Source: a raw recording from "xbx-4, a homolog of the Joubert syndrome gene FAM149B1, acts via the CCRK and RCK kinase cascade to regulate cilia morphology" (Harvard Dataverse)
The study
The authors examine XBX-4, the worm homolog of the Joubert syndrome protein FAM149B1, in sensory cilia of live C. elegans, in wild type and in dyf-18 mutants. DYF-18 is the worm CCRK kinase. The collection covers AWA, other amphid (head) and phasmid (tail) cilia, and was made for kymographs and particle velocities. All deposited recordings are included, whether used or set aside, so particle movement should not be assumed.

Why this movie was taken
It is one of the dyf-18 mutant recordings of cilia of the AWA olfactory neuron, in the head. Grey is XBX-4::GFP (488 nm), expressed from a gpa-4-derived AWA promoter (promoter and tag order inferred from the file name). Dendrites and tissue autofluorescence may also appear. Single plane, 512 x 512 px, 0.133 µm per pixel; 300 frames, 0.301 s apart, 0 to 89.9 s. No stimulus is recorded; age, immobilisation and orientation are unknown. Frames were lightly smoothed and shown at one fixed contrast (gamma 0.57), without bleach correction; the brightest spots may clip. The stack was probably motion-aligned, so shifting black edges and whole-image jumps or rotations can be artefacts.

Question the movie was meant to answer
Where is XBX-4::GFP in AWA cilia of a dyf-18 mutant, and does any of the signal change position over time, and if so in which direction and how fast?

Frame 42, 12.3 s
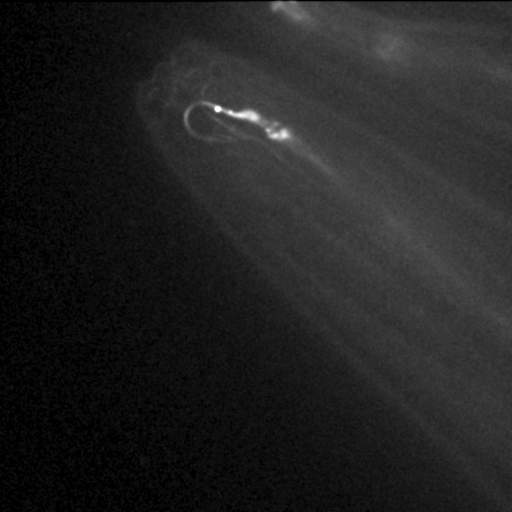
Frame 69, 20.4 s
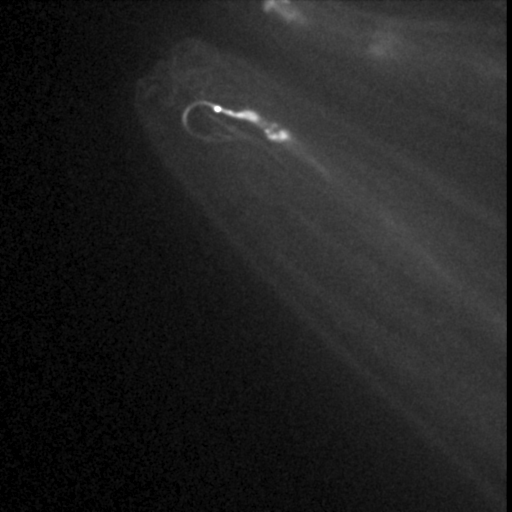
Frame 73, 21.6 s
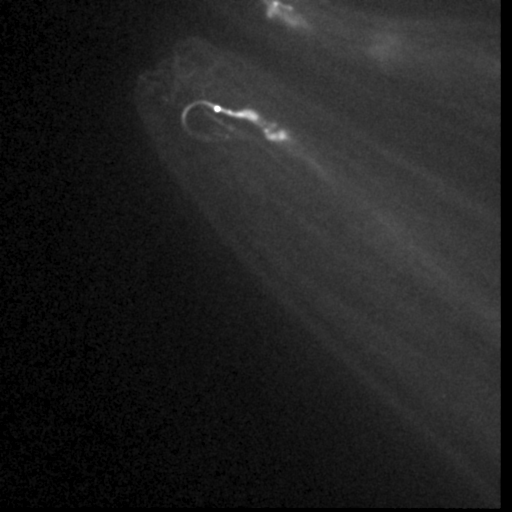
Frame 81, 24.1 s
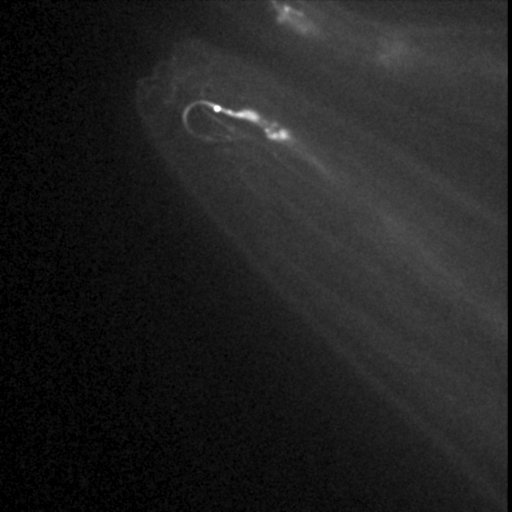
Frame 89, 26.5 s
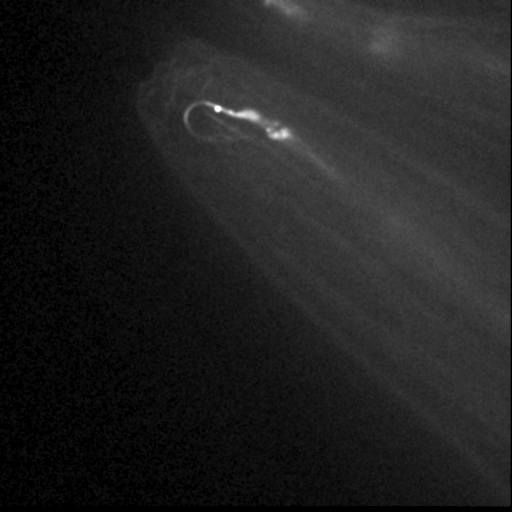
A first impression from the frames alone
XBX-4 also moves tipward before the bead, which challenges the bead as the ciliary base. From about 17 s a faint brightening approaches the bead from the swelling side at roughly 0.35 µm/s, reaches its proximal edge near 23 s, and a train emerges distally near 24 s. If this is one cargo, directed transport runs through the neck at a speed like that just beyond the bead. This fits an axoneme that already exists proximal to the bead, putting the base nearer the cluster and making the bead an intraciliary jam or varicosity. The alternative is motor-driven delivery in the distal dendrite up to a base at the bead. The position of the base decides whether the large pools are ciliary or periciliary.

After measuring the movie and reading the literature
Tipward transport seen before the bright bead
In one nerve-cell ending of one worm lacking the kinase DYF-18, packets of a Joubert-syndrome-related protein already creep towards the tip about 1.5 µm before a bright stationary bead, so the bead may lie inside the cilium and not at its entrance, although no marker of the entrance was imaged.

Two facts limit the claim. Transport before the brightest basal spot is seen in 1 of 4 dyf-18 movies, and nothing here marks the ciliary base.

In this head, a bright AWA process runs from a cluster through an elongated swelling and a thin neck to a bead and a curved cilium. The first reader saw one faint brightening cross the neck at 17-23 s. It is real: 0.37 µm/s in the re-registered kymograph. Of five neck events inspected, three are clear and two weak. Over the whole movie the neck favours 0.30 µm/s tipward, 3.3 times the best rearward score. Just beyond the bead the speed is 0.33 µm/s, doubling past +2.5 µm. Movement is secure from about -1.5 µm; further back, tests are not significant (p 0.145 and 0.24) and the evidence is mainly one track.

Do arrivals predict departures? Points 1.3 µm either side of the bead correlate at 7.8 s (r 0.54), matching uninterrupted travel, and velocity stacking agrees (lag 0 to -0.3 s). But rival lags compete, one correction removes the peak, and the rearward control reaches a similar r at an unrelated lag. I hold the link as likely. I did not match events one by one, and the bead is clipped, so passage inside it is unseen.

In three other dyf-18 movies tracks are detected just beyond a spot at the end of the swollen region, which favours a basal bead. Yet two of the three have a second peak 1.9-2.1 µm further out, inside the moving zone. Here a faint punctum at the end of the swelling precedes the bead by about 1.8 µm. If these correspond, the bead is the second peak and the punctum marks the start. This alignment was made after seeing the data.

Speed helps. Phasmid dendrites deliver IFT-B and IFT-A at 1.74-1.94 µm/s, whereas entry runs at about 0.1-0.4 µm/s before accelerating (PMC11970479, PMC11043347). The neck resembles proximal cilium more than dendrite, although the slow stretch is longer than a transition zone and the neurons and proteins differ.

So the observation stands. A bead inside the cilium is favoured at about 0.6 for this one process; a base nearer the cluster is not supported, since no directed movement was detected in the swelling, with limited sensitivity. Why material collects in the bead, and whether loss of DYF-18 causes it, are untested: wild-type recordings were unusable. The source study measured XBX-4 movement in these cilia, but its text was unavailable.

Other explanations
1. The bead is the base and the neck carries dendritic or periciliary delivery. For: in 3 of 3 other dyf-18 movies tracks are detected only beyond the brightest basal spot. Against: neck speed is about one fifth of published dendritic delivery and equals that just beyond the bead; base pauses of seconds are published, no added delay was resolved here. About 0.3.
2. Registration jitter, focus change or glow of the saturated bead. Against: jitter acts at zero lag, but neck lags grow with distance (1.8 s per 0.6 µm), and rearward speeds are weaker. About 0.03.
3. Overlap in a single plane with another process or a folded-back part of the same cilium. For: dyf-18 cilia loop in these movies. Against: same direction and speed on both sides of the bead. A z-stack is missing. About 0.07.
Separate from these: neck tracks are real but the arrival-departure match is chance among quasi-periodic trains, about 0.25. It would weaken 'through the bead', not the neck transport.

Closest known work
Nearest opened: PMC11970479 (passages). Phasmid IFT-B/A delivery in dendrites at 1.74/1.94 µm/s, pausing near the base, then entry at up to about 0.4 µm/s and acceleration after about 1.1 µm. Same: slow, then faster, tipward movement. Differs: neurons, proteins, single-molecule method.
PMC11043347 (passages): kinesin-II docks 0-400 nm from the base, about 100 to 350 nm/s across the transition zone, then faster. Same speed range; differs likewise.
PMC9391949 (passages): dyf-18 and dyf-5 in AWA cilium shape; no transport passage found.
PMC13126320 (passages): xbx-4 behaviour; no XBX-4 transport passage found.
PMC11593760 (passages): IFT inhibition in AWA; no XBX-4 passage found.
PMC3555793 (abstract only): DYF-5, cilium length and IFT.
Maurya and Sengupta 2021 (source): not readable.
Left as possibly new: only the position of a stationary XBX-4 bead about 1.5-2 µm inside the moving zone, in one dyf-18 AWA process.

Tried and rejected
Could the processing produce it? Kymographs average 11 lines across a 5-pixel-wide strip, with a moving baseline and sub-pixel re-registration on already aligned, smoothed, 8-bit frames. None creates lags increasing with distance, and rearward speeds scored lower, but baseline removal can favour quasi-periodic lags and a single plane can merge overlapping processes.
Went against or gave nothing: -2.1 to -1.5 and -2.6 to -1.6 µm not significant; rival lags in halves, subsets and position pairs; raw swelling subtraction removes the cross-bead peak, regression does not; rearward control reaches r 0.43 at 4.5 s; +3.5 to +4.5 µm has no usable lag; the block-shuffle test is also positive in the cluster gap and swelling, where tipward and rearward scores are equal, so direction there is absent. Trying several windows and lags was not corrected for.
Movie 016, second filament: signals correlate across a bead (lag 1.5 s over 2.4 µm, r 0.66), but which end is the base is unknown, so it is not counted.
Not run: event-by-event matching of arrivals and departures; bead gain over time (clipped); wild-type comparison (a check too disturbed).

